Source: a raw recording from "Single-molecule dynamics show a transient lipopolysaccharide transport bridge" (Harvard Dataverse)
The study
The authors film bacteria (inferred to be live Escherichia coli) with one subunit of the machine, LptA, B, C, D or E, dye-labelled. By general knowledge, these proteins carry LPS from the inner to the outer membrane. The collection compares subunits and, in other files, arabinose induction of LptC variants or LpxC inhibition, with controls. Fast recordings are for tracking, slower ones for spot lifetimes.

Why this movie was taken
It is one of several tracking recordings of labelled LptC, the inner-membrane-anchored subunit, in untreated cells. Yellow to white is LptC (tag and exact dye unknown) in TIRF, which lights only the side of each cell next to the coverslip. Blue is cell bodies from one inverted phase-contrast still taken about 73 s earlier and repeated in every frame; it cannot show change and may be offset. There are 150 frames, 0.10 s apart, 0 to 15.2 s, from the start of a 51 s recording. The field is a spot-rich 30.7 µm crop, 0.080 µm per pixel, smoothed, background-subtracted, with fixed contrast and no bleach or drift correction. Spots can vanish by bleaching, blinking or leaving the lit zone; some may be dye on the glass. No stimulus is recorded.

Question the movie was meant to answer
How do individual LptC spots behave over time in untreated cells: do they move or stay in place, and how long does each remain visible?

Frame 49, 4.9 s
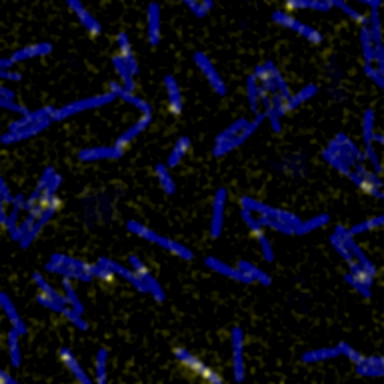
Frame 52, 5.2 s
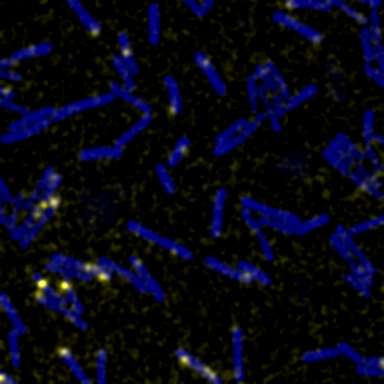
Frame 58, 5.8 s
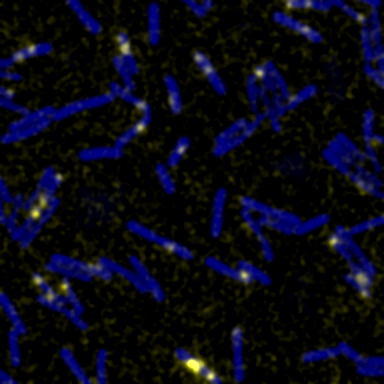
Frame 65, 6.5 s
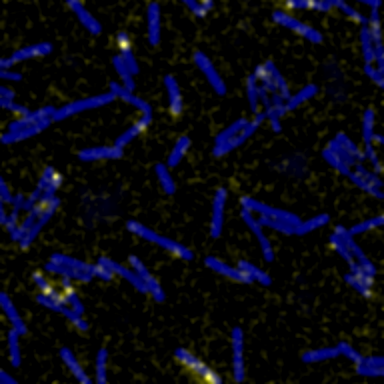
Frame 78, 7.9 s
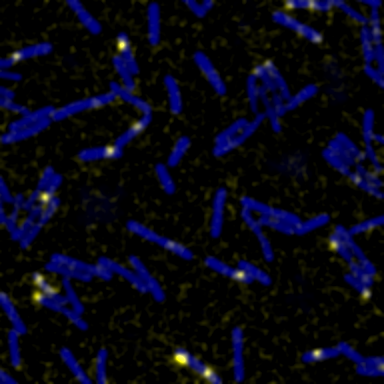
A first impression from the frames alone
An LptC site at a cell contact stays occupied for about 7 s, then goes silent. Frames: nearly every sampled frame from 4.7 to 11.6 s has a focus within a stretch of about 0.8 µm at this contact. It lies mainly at one station until about 7.3 s, then at another about 0.6 µm away from 8.2 to 10.8 s. Sampled frames from 11.7 s show no clear focus there. The notes reported a 0.9 s hold and a brief dark spell at this place, but not the long occupancy around them. Knowledge: a freely drifting inner-membrane protein should leave such a stretch within a few seconds. Inference: LptC may be retained or repeatedly recaptured at a lasting transport site. Curved pole geometry, several molecules, or one slow molecule with a blinking dye could also do this. Continuity is known only for the sampled frames and the intervals in the notes.

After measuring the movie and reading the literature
Slow wandering transport protein, not a fixed site
A spot of the membrane protein LptC that seemed to sit at a cell contact for 7 seconds is best explained as one or two slowly wandering molecules near one end of a single cell, with pauses of about a second, much like other LptC spots in the same recordings.

LptC is anchored in the inner membrane and can join a protein bridge that carries LPS to the outer membrane. The first reader saw LptC light near a contact between two short cells from 4.7 to 11.6 s, then nothing, and suggested a lasting transport site with two stations.

What could not be tested comes first: there is no labelled bridge partner, the last 36 s is missing, stoichiometry is unresolved, and other contacts were not surveyed. This is one event in one cell.

The occupancy is real: a focus in 85.5% of frames 47-115 and none in 116-150. Every-frame viewing changes its meaning. The focus belongs to the left cell. After flickers and a run at 52-66 comes a 0.7 s faint or dark gap, then an unbroken track at 74-115. It slides over about 0.8 µm, crosses the cell width several times, pauses for about 1 s on the side away from the contact, returns at 108-113 to where the early run had been, and vanishes within about two frames. The two 'stations' arose partly from sampling stills from a moving path. Drift is at most 1 px.

In that track brightness falls as the focus leaves the cell midline (r = -0.82), as expected for a molecule climbing out of the TIRF layer on a curved cell. This, with residual signal in the gap, makes one molecule throughout likely but not proven.

Is 7 s too long for a drifting protein? Its apparent diffusion coefficient is in the middle of this movie's tracks, and 4 of 32 other cell windows are occupied as persistently. In simulated free diffusion 35% of molecules stay within 1.25 µm for 7 s; 11% do so while visible as often as here, or 3% to 15% depending on lit depth. The premise that a free protein must leave within a few seconds fails at this mobility near a pole.

Two measurements go against purely free diffusion. The 1 s hold never arose in 812 simulated tracks, though 27 of 202 other LptC tracks in four movies hold at least as tightly, unevenly: 0 of 21 in one movie. And new tracks start near an ended one more often than by chance (35 of 113 against 11.6), which fits either the same molecule reappearing or local recapture. Pauses may be transient bridge binding, the subject announced by the source paper's title, but that is inference; the paper could not be opened.

The nearest paper opened, on TonB and FepA, already describes confined single-molecule motion in E. coli membranes. What remains is an ordinary slow LptC track.

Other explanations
1. Lasting site at the contact that retains or recaptures LptC. Against: about 1.2 µm axial and 0.7 µm lateral roaming on one cell, mostly away from the contact late on, with holds at two different places. For: two holds, earlier visits near this pole, and the excess of nearby restarts across the movie. About 4%.

2. Two successive molecules (52-66, 74-115). For: the 0.7 s gap. Against: residual signal in the gap (mean 1,691 against a maximum 7-frame mean of 991 afterwards), and similar brightness at the same lateral position (-0.30 to -0.15 µm: 9,687 in 12 frames early, 10,816 in 5 frames late). About 30%; needs no site.

3. Transient binding into a bridge during the pauses. Fits holds tighter than simulated diffusion. Untested, as no bridge partner is labelled. About 50% for the pauses only. Motion along the line of sight at the cell edge can hide part of a lateral step, but the simulation included that projection.

4. Dye on glass: excluded for this focus, which moves about 1 µm within the cell.

5. Stage drift: excluded, at most 1 px between blocks.

6. Several molecules or an aggregate: median peak is at the 92nd percentile, so a dimer is possible and stoichiometry is unresolved.

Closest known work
Nearest paper opened: PMC5147803 (Lill et al. 2016, passages read). Single-molecule tracking of TonB in the E. coli inner membrane and FepA in the outer membrane, both confined (radius 0.27 and 0.18 µm), modelled with membrane curvature and exposure blur. Same: a membrane protein stays local without needing a special site. Differs: other proteins, and a much larger fitted microscopic diffusion coefficient (TonB about 5.4 µm2/s). Left as new: only that one LptC track behaves in a comparable local way.

PMC10842706 (Törk et al. 2023, not openable; citation confirmed): same data; title reports transient bridges.

PMC11458178 and PMC12498426 (passages read): structural and spectroscopic dynamics of LptB2FGC, citing the source paper; no in-cell tracking in the passages read.

PMC12644819 (searched inside): the match shown is a citation of the source paper.

PMC13742822 and PMC12738788 (searched inside, no match).

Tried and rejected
Fixed trap at the contact: rejected by axial and lateral coordinates. Unusual occupancy: rejected, 4 of 32 other cell windows match, and 41 off-cell windows average 5%. Unusual diffusion: rejected, mid-population. Drift: at most 1 px. 

Corrected: the first crop was misplaced (fixed). Early simulations used 0.05 µm localisation error or D too low for the observed apparent D; replaced by a check. The 17% hold figure of a check included the very bright cell and the focal track; the cleaner count is 8 of 41. The 11% joint figure of a check is sensitive to lit depth. The static-spot hold values of 0.000 are failed refinements and are ignored. 

Inconclusive: restart excess 35 of 113 against 11.6.

